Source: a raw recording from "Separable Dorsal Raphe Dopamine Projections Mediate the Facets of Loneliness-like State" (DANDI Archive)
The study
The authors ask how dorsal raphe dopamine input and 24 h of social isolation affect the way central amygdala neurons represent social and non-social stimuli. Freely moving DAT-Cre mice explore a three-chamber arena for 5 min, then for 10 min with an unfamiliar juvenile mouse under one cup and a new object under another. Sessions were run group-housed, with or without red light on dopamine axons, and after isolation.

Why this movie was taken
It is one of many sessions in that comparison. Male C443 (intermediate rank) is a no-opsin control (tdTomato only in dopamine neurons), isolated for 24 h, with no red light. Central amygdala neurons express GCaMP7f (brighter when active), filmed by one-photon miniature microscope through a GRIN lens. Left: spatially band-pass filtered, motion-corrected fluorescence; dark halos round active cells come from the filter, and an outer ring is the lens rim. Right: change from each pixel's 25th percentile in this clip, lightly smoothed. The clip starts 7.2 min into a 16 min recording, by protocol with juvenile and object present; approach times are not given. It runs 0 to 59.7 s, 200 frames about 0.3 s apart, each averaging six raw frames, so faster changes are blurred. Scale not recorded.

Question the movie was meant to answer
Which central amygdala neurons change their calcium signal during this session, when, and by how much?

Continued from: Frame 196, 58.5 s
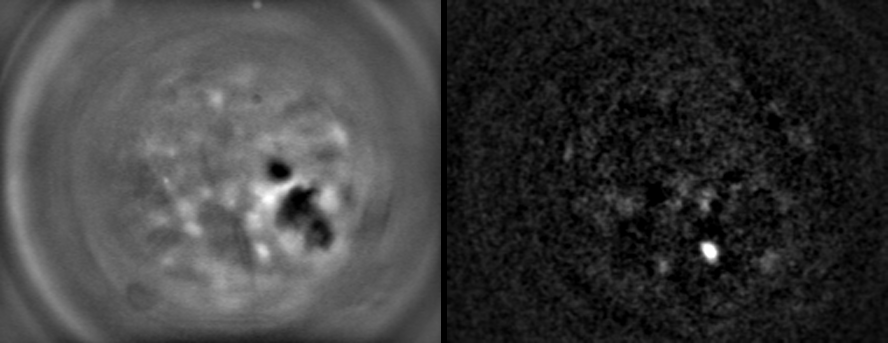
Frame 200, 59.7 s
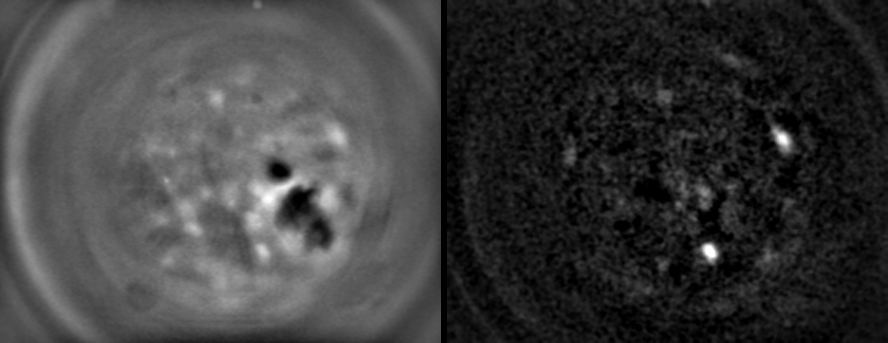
The neuron near the far tissue edge, across the dark tissue from the row, starts a strong burst while the cell at the far end of the row is still clearing calcium. Its GCaMP7f signal is absent at 58.8 s, visible at 59.1 s and steadily brighter through 59.7 s, so calcium entry still outpaces clearance as the clip ends. The lens rim shifts slightly at the same onset, but the signal keeps growing while the rim pattern changes little, and the matching cell-sized spot in the filtered image brightens. Real spiking is therefore likelier than movement, though movement may add to its elongated shape. A small transient arose in the same spot near 17 s, and a larger one close by near 42 s, so this source has probably fired before. The fainter patch near the tissue edge is less certain.

The row-end neuron still looks intense, but its calcium has fallen by more than a third since 56.1 s, so it is winding down while its far neighbour rises. The two overlap, but the row-end cell's decline began first, so this pair says little about mutual silencing. The weak spots in the row only flicker. Over this minute, activity stays sparse and staggered; without approach times, it cannot be assigned to juvenile or object.

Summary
Central amygdala neurons are mostly GABAergic and inhibit one another. When they fire, calcium enters and brightens GCaMP7f; the signal then fades over seconds.

Activity over this minute is sparse and staggered. The first neuron, in the middle of the row beside the dark tissue, is already raised at 0.0 s, rises at 2.7 s, peaks near 3.9 s and fades slowly. A different neuron, beside the round dark patch, starts at 14.7 s, holds to about 22 s and declines into the 30s. The distant neuron, away from the row, bursts near 6, 18, 27 and 42 s. The row-end neuron bursts seven times, near 12, 17, 30.6, 37.5, 44, 48 and 56 s. A source near the far tissue edge rises near 17, 42 and 59 s, and a streak between the dark patches at 21, 35 and 44 s. Activity loosely clusters at 15 to 18 s and 41 to 44 s. Fleeting patterns that track lens-rim shifts, as at 29.4 and 42.6 s, were mostly movement.

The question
This movie answers it for several cells. In filtered-fluorescence units, the row-end neuron rises by about 14, 9, 12, 9, 16, 16 and 19 in its seven bursts. Its last peaks are tallest, about 31 and 32 above its lowest level, partly because each begins before the previous calcium clears. The distant neuron rises by about 9, 11, 15 and 12, the round-patch neuron by about 10 and the first by about 6 above its level at the start. The far-edge source gains about 12 by 59.7 s, still rising. The streak gains about 12 to 14 each time, but its identity is uncertain. These units rank changes; they do not count spikes. One minute, without approach times, cannot show effects of juvenile, object, isolation or dopamine.

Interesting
1. The row-end and distant neurons lose half their signal in roughly 4 to 6 s after most bursts, whatever the size. Fast GCaMP7f responses can halve in about 0.3 s in fly visual neurons [PMC10060165]. Slow calcium clearance, indicator buffering or tapering spikes could explain the tail. I am confident of the slow decay, less of its cause. Slice recordings of spikes and GCaMP7f together could test it.

2. Row-end bursts are not followed by any consistent dip in other cells. In lateral central amygdala slices, about 29% of pairs are connected, mostly one way, and one cell can halt another's firing [PMC5364643], so unconnected pairs or masking excitation would fit. Confidence is low: low resting calcium hides inhibition and seven bursts are few. Full-session cross-correlation, or stimulating single cells while recording others, could test it.

3. The streak rises within about a second and decays over many seconds three times, twice without the row-end neuron. Measured tissue shifts are far too small to explain it. It is probably a partly hidden neuron or process, though a vessel change remains possible. Two-photon imaging with a vessel dye, or calcium-independent fluorescence, would separate these.

